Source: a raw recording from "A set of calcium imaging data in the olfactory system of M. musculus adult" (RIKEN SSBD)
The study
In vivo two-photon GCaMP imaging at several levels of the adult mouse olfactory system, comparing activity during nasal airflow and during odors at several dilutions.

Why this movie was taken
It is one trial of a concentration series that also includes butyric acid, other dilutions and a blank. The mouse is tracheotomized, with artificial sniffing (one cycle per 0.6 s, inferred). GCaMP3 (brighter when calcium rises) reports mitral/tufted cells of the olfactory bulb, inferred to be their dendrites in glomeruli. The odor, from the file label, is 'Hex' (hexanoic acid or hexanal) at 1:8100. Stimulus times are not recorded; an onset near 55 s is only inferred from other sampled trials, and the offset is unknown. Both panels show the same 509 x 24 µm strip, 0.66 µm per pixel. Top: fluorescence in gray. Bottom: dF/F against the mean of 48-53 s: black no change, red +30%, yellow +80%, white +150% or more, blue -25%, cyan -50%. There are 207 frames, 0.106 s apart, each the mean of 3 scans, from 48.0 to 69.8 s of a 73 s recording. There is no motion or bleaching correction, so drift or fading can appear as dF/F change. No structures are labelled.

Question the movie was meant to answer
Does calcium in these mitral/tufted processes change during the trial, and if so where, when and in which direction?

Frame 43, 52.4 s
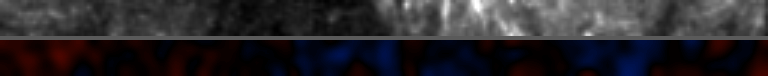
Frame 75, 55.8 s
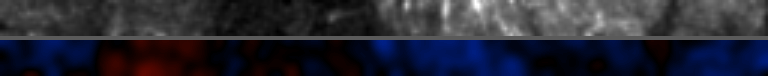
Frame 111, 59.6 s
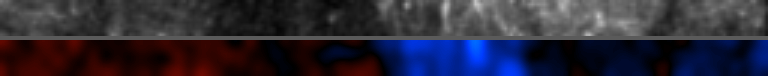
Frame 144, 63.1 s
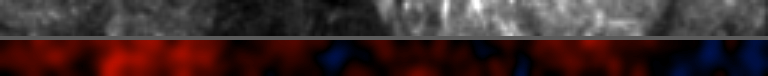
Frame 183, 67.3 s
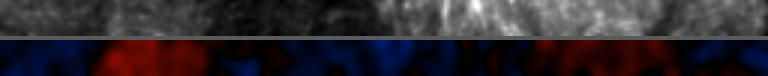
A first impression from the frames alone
Tuft calcium sinks slowly for several seconds, then is released quickly. Seen: the tufts fall from near baseline at about 54 s to roughly 20% below it at 58-61 s, then return to baseline by 63.1 s, while the adjoining processes stay near baseline for most of that time. Established: sensory input, interneuron inhibition and reduced presynaptic glutamate can all shape mitral/tufted calcium. Inference: the slow build and faster release suggest inhibition or input loss that accumulates over many sniffs and is relieved near odor end. The decline appears to begin about a second before the inferred odor onset, so either that onset time is wrong or a pre-odor state change contributes.

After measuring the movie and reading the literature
One glomerulus dims during odor, recovers at offset
In one trial with a faint odor, one cluster of output-neuron branches in a mouse's smell center lost calcium signal and sniff rhythm and recovered around the time the odor probably ended, but part of the dimming came before the odor and its slow build-up was not repeated.

The dimming is there, but its slow build-up is not securely tied to odor. In this one trial the streaky tufts fall to 24-28% below baseline at 58.8-60.7 s, begin to recover at about 61 s and are back by 63.2 s. The change ends sharply at the tuft border. The adjoining right patch stays near baseline during the trough, then rises at release.

Evidence against tight odor-locking comes first. About 11 of the 27 points were lost at 53-55 s, before the odor, followed by a shelf until 56.3 s. The same tufts sink to -16% at 67-69 s with no odor expected. In the only other Hex trial, 1:900, they are 15% low during odor but were already that low just before it, with sniff rhythm already at half. The blank shows no such drop (1 of 1), and butyric acid excites the tufts (2 of 2).

Evidence for odor suppression remains. Butyric acid responses mark the odor window: half-rise at 55.3-55.5 s, half-fall at 61.4-61.5 s. In the Hex 1:8100 trial the far-right region is suppressed 0.4 s after 55 s, so odor had arrived. The tufts then lose another 15 points, their sniff ripple falls from 0.113 to 0.049 (blank unchanged), and release starts at 61.0 s, near odor end. Rhythm falls even relative to the dimmer mean, from about 12 to 6.3%, which a plain loss of light would not give. Focus and blood-flow effects are unlikely but untested, lacking a calcium-insensitive channel.

Is the fall slower than the release? Over the whole course, yes: 6.3 s against 2.6 s. Counted only from 55 s, the fall half-time is 2.5 s (1.0-3.1) and the release half-time about 0.6-1.8 s; these overlap. The indicator does not impose the slow fall, since these tufts drop about 100 points in 1.3 s after butyric acid. A delayed rather than accumulating suppression is possible, as the far-right region is late by 2.2-2.4 s in both butyric acid trials.

Averaging cannot produce this course; display gamma alters its size only. The short excerpt leaves 5 s of baseline, so drift is poorly bounded.

Most likely this is known odor suppression of one mitral/tufted glomerulus plus spontaneous drift. The nearest opened paper, PMC8059884, reports suppressed glomeruli, usually with reduced glutamate. Whether drive falls or inhibition rises here is untested. The likely source paper, Iwata et al. 2017, could not be read. Randomized repeats with valve times and paired glutamate and calcium imaging would separate odor suppression from drift.

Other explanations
1. Spontaneous drift of this glomerulus, by chance matching the odor window. For: falls begin before 55 s in 2 of 2 Hex trials; rhythm was already halved before 55 s in Hex 1:900; -16% late dip with reduced rhythm; blank region L2 reaches slopes of -11.7 %/s. Against: depth and rhythm loss beyond anything in the one blank (lowest 2.4-s rhythm ratio 0.72 in this ROI and 0.60 in any ROI; about 0.4 here), release near odor end. Sole cause about 25%; contributor to the first 11 points about 65%.

2. Suppression that truly accumulates over sniffs (first reader's reading; a special form of the best explanation). For: second fall at 56.5-59 s, half-time 2.5 s (1.0-3.1) against 0.4 s (0.2-0.8) in R2 of the same trial. Against: n = 1 trial; no odor-locked fall in Hex 1:900; R2 itself is late (2.2-2.4 s) in 2 of 2 butyric acid trials, so a delay rather than accumulation is also possible. About 10%.

3. Focus shift, motion, bleaching, blood flow. For: no correction, no calcium-insensitive channel. Against: negligible lateral drift, sharp border, opposite changes nearby, full recovery, relative rhythm loss. About 5%.

4. Odor arrived earlier than 55 s. Against: R2 in this trial and the tufts in 2 butyric acid trials change only at 55 s. About 5%.

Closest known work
Nearest: PMC8059884 (opened), imaging of glutamate and calcium in mitral/tufted tufts. Same: odor-evoked suppression below baseline in single glomeruli, and varied slow courses over many inhalations. Suppressive calcium responses nearly always came with reduced glutamate, favoring loss of excitatory drive. Differs: other indicators; no claim on this fall-and-release form in the passages read. Left as new: only one example of a possibly gradual suppression, unrepeated.

PMC11908152 (opened): awake mitral/tufted glomeruli across concentrations. Same: glomeruli only suppressed (14%), or suppressed at low and excited at higher concentration (10%). Differs: other odors; amplitudes rather than kinetics.

PMC6597857 (opened): artificial inhalation, two-photon imaging of mitral and tufted cells. Same: inhalation-linked odor suppression, reported as sparse. Differs: 0.25 Hz inhalation, phasic averages.

PMC7335155 (opened): sensory neurons; mentions inhibitory odor responses, easier to see in glomeruli. Differs: input side, mixtures.

PMC7378796 (opened): sniff-locking of sensory and output neurons, cites Iwata 2017. Differs: this suppression is not addressed in the passages read.

PMC3610170, PMC7073388, PMC13116878 (opened): nothing closer.

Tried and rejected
- Lateral drift, saturation, repeated frames: measured, not responsible. Axial focus cannot be tested directly.
- Processing: the frames are means of 3 scans, the excerpt omits the first 48 s, and the display is gamma-compressed. Averaging cannot create a 6-s course. Gamma changes the size (-21 to -34%) but not the drop or the rhythm loss. The excerpt limits the baseline to 5 s, so slow drift is poorly known and could produce part of the drop.
- Single ramp: rejected in favor of pre-odor step, shelf, second fall.
- Slow indicator: rejected by the fast post-butyric-acid drop.
- Faster release than fall: not established, ranges overlap when counted from 55 s.
- Hex 1:900 as a clean repeat: rejected, no fall relative to 54.1-55 s. Its hinge fit also hit a bound.
- Rhythm loss as specific to odor: not specific, it also occurs before odor in Hex 1:900.
- Slope size alone: rejected, blank regions reach similar slopes.
- Pre-odor dip common to all trials: rejected, present in 2 of 2 Hex and 0 of 3 other trials.

